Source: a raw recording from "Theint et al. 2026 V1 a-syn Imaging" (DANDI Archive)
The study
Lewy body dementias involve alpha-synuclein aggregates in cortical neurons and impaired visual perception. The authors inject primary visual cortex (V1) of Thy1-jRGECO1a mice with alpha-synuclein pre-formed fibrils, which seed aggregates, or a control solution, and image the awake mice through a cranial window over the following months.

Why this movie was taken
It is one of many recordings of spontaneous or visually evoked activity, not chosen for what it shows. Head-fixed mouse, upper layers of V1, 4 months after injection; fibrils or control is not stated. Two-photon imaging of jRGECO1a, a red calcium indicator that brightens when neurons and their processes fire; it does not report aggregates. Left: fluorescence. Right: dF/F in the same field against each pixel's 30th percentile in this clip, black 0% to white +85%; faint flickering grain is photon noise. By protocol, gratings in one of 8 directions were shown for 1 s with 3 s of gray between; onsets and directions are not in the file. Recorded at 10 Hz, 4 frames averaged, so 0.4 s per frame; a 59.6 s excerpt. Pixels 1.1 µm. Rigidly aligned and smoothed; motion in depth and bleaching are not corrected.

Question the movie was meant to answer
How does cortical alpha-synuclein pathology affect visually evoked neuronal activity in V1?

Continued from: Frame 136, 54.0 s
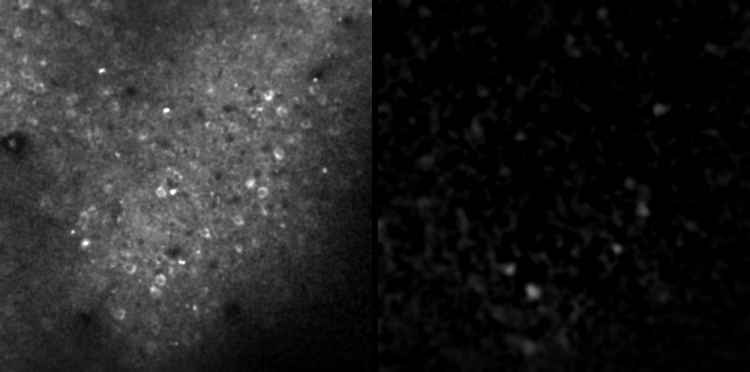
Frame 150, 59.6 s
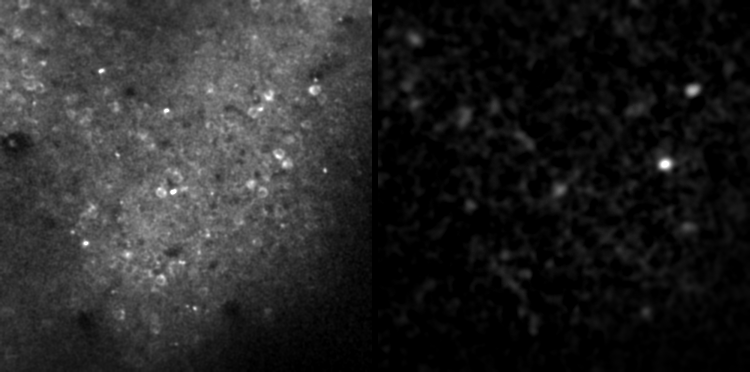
V1 closes the clip as it began, with a few neurons firing in turn over a weak, roughly rhythmic shared signal. At 54.8 s the right-of-centre cell is strongly active while almost the whole field is below baseline and many rings stay sharp, so neither haze nor general refocusing explains it. The upper-right soma beside the dark gap is weakly active from 56.0 to 56.8 s, silent from 57.2 to 58.4 s and bright again from 58.8 to 59.6 s, extending its roughly 4 s recurrence. At 56.4 s a soma in the upper-right cluster and one at the upper left fire strongly together.

Lower-left neuropil rises at 56.8 to 57.6 s, again about 4 s after the last rise. The ring beside the central solid spot, in focus throughout, reaches the top of the range at 57.2 s, is still bright at 57.6 s and nearly gone by 58.4 s. This is a convincing burst followed by clearance, and it shows directly that a focused cell here can lose more than half its signal in 0.4 s. By 59.6 s another soma, upper right of centre, is brightest, probably newly firing.

The rhythm probably reflects gratings, but without onsets or treatment identity this clip cannot show an effect of synuclein.

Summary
Upper-layer V1 neurons receive thalamic and local cortical input; when they spike, calcium enters and jRGECO1a brightens quickly, then loses half its signal in about 0.1 to 0.4 s (PMC6181368, PMC4846379). Cells can therefore vanish between 0.4 s frames without leaving focus. Over this minute, firing stayed sparse and passed between small sets of cells. Near-silence at 0.0 s gave way to a strong transient by 0.4 s, then to changing sets of active cells. Broad recruitments came near 13.2 and 28.4 to 29.6 s; tissue movement contributed to both, most clearly at 29.2 to 29.6 s, when rings blur as the neuropil reaches its highest level. The clearest single-cell evidence includes left-side and upper-left somata sustained from 28.8 to 29.6 s, and an in-focus central ring at the top of the range at 57.2 s and nearly gone by 58.4 s.

Lower-left neuropil rose every 4.0 s throughout, from 1.2 s to 57.2 s, each rise usually followed within about 1 s by a field-wide fall. An upper-right soma beside a dark gap fired in nearly every cycle from 3.2 s, beginning more than 1 s before the neuropil peak. Turnovers such as 53.2 to 54.0 s happened with the tissue in focus, so they are mostly firing.

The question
This movie does not answer how synuclein pathology affects visually evoked activity. Treatment is unknown, there is no comparison animal of known treatment or pre-injection recording, and jRGECO1a does not report aggregates. Without grating onsets and directions, tuning cannot be measured and individual evoked and spontaneous transients cannot be separated.

The movie does show that neurons in this field still fire strongly four months after injection (28.8, 57.2 s), and that about half of the measured active sites are locked to the 4 s stimulus period but almost none to nearby periods. Grating clips from two other mice, and from this mouse at 6 months, carry the same period; a clip recorded in front of a black screen does not. Visual responses are therefore very likely here, whichever injection this mouse had. Sparse activity can occur in healthy V1, so the quiet frames (0.0, 59.6 s) are not evidence of damage.

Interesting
1. Two groups fire at different points of the cycle: the upper-right soma and a few others early, the lower-left neuropil and most locked cells about 1 s later (20.4 then 21.2 s, 44.4 then 45.2 s). With 1 s gratings these could be onset and offset responses, or a cell active during gray and one driven by the grating. Confidence is high for the timing, low for its meaning. Align to grating onsets across directions, with blank trials.

2. The rhythmic neuropil signal is strongest at the lower left. Locally concentrated visual input could produce this. Absorption by blood and stimulus-linked movement are less likely, because solid bright spots stay nearly constant through the cycle and outlines do not shift with it; small depth shifts remain possible. Confidence is high for the rhythm, moderate for a visual cause. Map retinotopy, track pupil and running, and image a calcium-insensitive fluorophore in the same cells.

3. Solid bright spots persist from 0.0 to 59.6 s; at 13.6, 25.2, 29.6 and 53.6 s a soma lights up around the lower-left spot at nearly the same cycle phase, so it is probably a responsive neuron carrying a deposit. Lysosomal jRGECO1a is known in V1 without disease (PMC4846379). Confidence is moderate for deposits, very low for any disease link. Stain for LAMP1 and phosphorylated synuclein in the same cells, comparing fibril and control mice.

